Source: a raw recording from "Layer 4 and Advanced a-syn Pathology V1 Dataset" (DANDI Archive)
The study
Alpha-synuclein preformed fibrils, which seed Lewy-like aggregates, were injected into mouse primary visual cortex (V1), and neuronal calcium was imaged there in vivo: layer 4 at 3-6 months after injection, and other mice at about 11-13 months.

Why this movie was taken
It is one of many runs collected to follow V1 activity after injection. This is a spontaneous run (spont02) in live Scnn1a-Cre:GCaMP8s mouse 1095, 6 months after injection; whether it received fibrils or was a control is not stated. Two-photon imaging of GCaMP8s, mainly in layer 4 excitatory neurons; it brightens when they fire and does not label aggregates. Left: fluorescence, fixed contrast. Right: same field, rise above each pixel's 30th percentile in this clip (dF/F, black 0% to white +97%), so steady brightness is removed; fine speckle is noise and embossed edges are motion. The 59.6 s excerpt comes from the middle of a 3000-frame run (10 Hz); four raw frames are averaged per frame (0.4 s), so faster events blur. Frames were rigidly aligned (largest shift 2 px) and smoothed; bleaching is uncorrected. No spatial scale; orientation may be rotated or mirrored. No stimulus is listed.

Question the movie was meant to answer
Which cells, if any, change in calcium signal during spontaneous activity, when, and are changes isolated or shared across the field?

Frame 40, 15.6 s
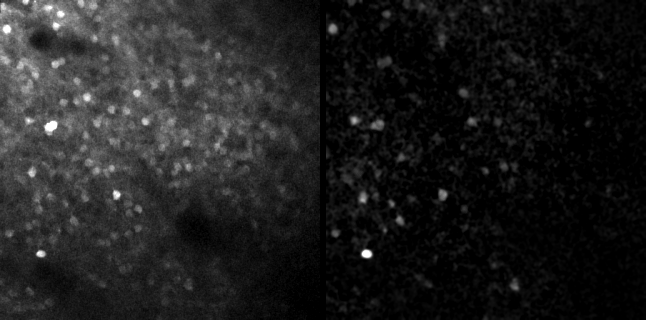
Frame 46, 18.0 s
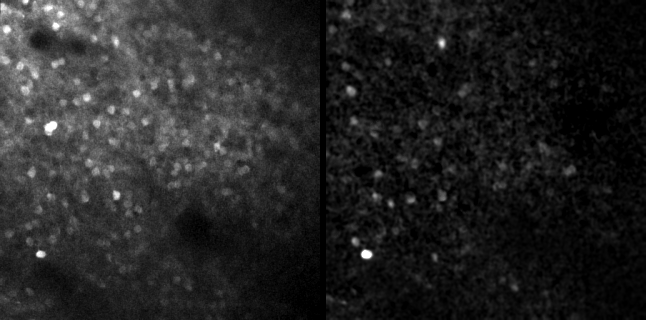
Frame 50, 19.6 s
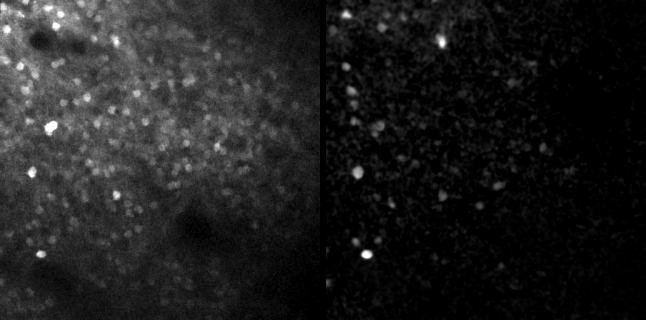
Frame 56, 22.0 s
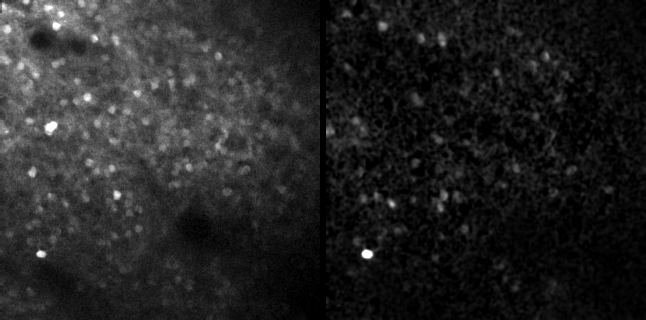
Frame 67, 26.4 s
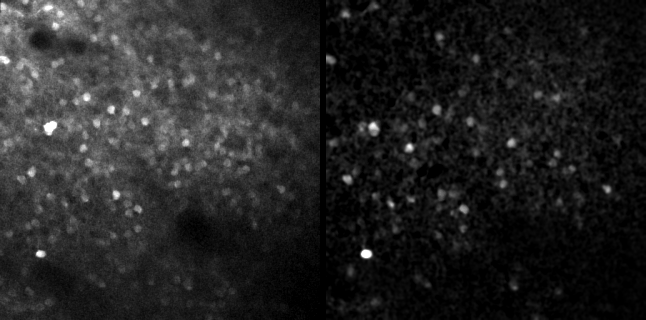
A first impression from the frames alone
The leader's long activity coincides with two other long, moderate elevations. Seen: the tiny spot is raised in nearly every sampled frame from 10.0 to 30.4 s, strengthens again at 26.4-27.6 s, and is no longer clear from 30.8 s. The larger soma beside it is raised in most sampled frames from 11.6 to 34.0 s. The leader is raised from about 8.4 to 31 s. The notes describe the onsets of the first two but not these long courses. The larger soma's location looks like a dark hole at 1.6 and 6.8 s, so its 30th-percentile baseline may already include activity and its dF/F may be underestimated. Inference: a local epoch of raised drive or excitability lasting tens of seconds could act on several cells. Slow focus drift ending near 30.8 s could also unite them.

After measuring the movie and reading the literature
Three long brightenings overlap; why is unresolved
Three neighbouring objects in mouse visual cortex really do stay bright together for about 18 seconds, but the shared part of their time course can also be predicted from slow changes in the background image elsewhere in the field, so ordinary shared activity and a slow focus change cannot be separated.

The decisive test came out against a confident reading. The overlap of three long brightenings is real, but whether it is shared activity or partly a slow image change cannot be decided here.

The movie shows spontaneous calcium signals in mouse visual cortex; treatment is not stated. In raw-scaled traces the leader is above half-maximum from 12.8 to 31.2 s, the tiny spot from 9.6 to 30.4 s and the soma from 7.6 to 34.8 s, so all three share 17.6 s. The soma was muted by its baseline. Onsets and offsets are staggered, the soma rises again at 47-57 s without the spot, and fast fluctuations are uncorrelated. They have three of the four longest runs of 74 active cells, so the trio is selected.

Individual elevations look like activity: the leader brightens about 2.5-fold with unchanged shape, and the spot's frame-to-frame variation doubles. Silent cells nearby change by about 1% and vessels do not step with the epoch.

The sharing is the weak point. Against simple time shifts, slow sharing exceeds chance in this movie and in all four other testable ones. Removing a quadratic trend leaves clear excess in only two of those four and in this one. Removing slow components of non-cell texture as well leaves none in any of the five, and texture from the opposite half of the field lowers the trio's correlations from about 0.7 to 0.2-0.36. Non-cell texture changes reproducibly, by 18% of its spatial variation across the field and 32% nearby, although comparable changes occur at other times. This texture may hold active neuropil and blurred cells, so removing it may remove real activity. A z-stack or a second colour would separate these; neither exists.

The overlap would be so complete in about 2% of random placements, before selection. Lower-left enrichment is nominally significant, but other cells there do not rise on average, some run opposite, and 0 of 4 other testable movies show it. A drive on the whole patch is not supported.

Processing matters: four-frame averaging cannot make an 18-s overlap, but one plane can turn axial movement into brightness, and a one-minute excerpt makes long runs overlap easily.

Slow correlation with weak fast correlation is known in isolated mouse cortex (PMC5766587). What is left is one unresolved instance in layer 4. Cause, behaviour, spiking and any link to fibrils are untested. Weights: ordinary, partly shared activity 45%; focus change contributing materially 30%; coincidence 20%; patch-specific drive 5%.

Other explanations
1. Slow focus or tissue change contributing materially to the shared part, about 30%. For: the texture regression above; non-cell texture changes reproducibly between the epoch and the rest by 18% of its spatial SD across the field and 32% lower-left (even/odd frame r 0.89 and 0.92); local texture contrast is about 10% higher in the epoch than after 36 s, and a component with 11% of variance tracks it at 0.62. Against: registered residual shifts within about 0.35 px; silent lower-left cells change 1.4% (ring-subtracted); vessels do not step with the epoch; first two local texture components, with modulated cells masked, track it only at -0.13 and -0.33; similar texture changes occur between other periods without this epoch (24% pre v post); leader shape constant. That texture test is weak: simulated 3-10% mixing with other tissue would not show in its first two components, 20% did.
2. Coincidence of three independent long events, about 20%. For: fast independence, post-hoc choice, no excess sharing after texture removal; runs this long share some time in 61% of placements. Against: so complete an overlap in only 1.6-2.5% (uncorrected for selection).
3. Patch-specific drive or excitability, about 5%. For: lower-left enrichment 14/59 v 11/209, tile p 0.010-0.014. Against: 7/59 lower-left cells run opposite, no average rise, 0 of 4 other movies, and 0 of 37 lower-left cells follow the 10-30 s box at r>0.5 after full regression (may over-correct).
4. Fibril pathology: untestable; treatment unknown, aggregates unlabelled.

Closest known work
Nearest: PMC5766587 (passages read). Isolated mouse somatosensory cortex; firing fluctuates from milliseconds to tens of seconds, weak fast and stronger slow correlations. Same: slow sharing without fast sharing. Differs: in vitro, electrodes, groups split by layer.
PMC8643497 (passages read): striatal fibrils, layer 2/3 somatosensory cortex, nine months; more spontaneous activity, whisking-related (not stationary) correlation raised, transient kinetics unaltered. Differs: area, layer, injection site; passages read report no tens-of-seconds epochs.
PMC8376248 (passages read): spontaneous co-active ensembles, layer 2/3 mouse visual cortex. Differs: layer, frame-wise co-activity.
PMC5030095 (passages read): locomotion modulation in V1, layer 4 similar to layer 2/3; a possible state cause, no behaviour here.
Left as new: only this one instance in layer 4 imaging, with its cause unresolved.

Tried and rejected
- My first draft put 75% on shared co-fluctuation from circular-shift tests. These count any common trend or focus change as sharing; the nuisance regressions came out against it and the probability was lowered.
- Focus drift: not rejected for the shared part; unlikely alone to make the leader's 2.5-fold rise. A separating test needs a z-stack, an activity-independent channel or behaviour; none is available. The last lines of a check failed, so the component-skewness test was not obtained.
- Same cells a month earlier: registration 0.77 at vessel scale, 0.535 at cell scale, no convincing match.
- Distance dependence among sustained cells: not significant here (p 0.36).
- Tile test p about 0.001 with close ROIs weakened to 0.010-0.014 with wider spacing.
- Full-run baseline and recurrence in the 3000-frame run: not possible with this excerpt.
- Processing: 4-frame averaging blurs fast events and could merge bursts into smoother plateaus but cannot create an 18-s overlap; a single optical plane could turn axial movement into brightness change; a 59.6-s excerpt makes overlap of 18-27-s runs easy and trends look shared; the in-clip 30th-percentile baseline mutes the soma; clipping flattens the leader.

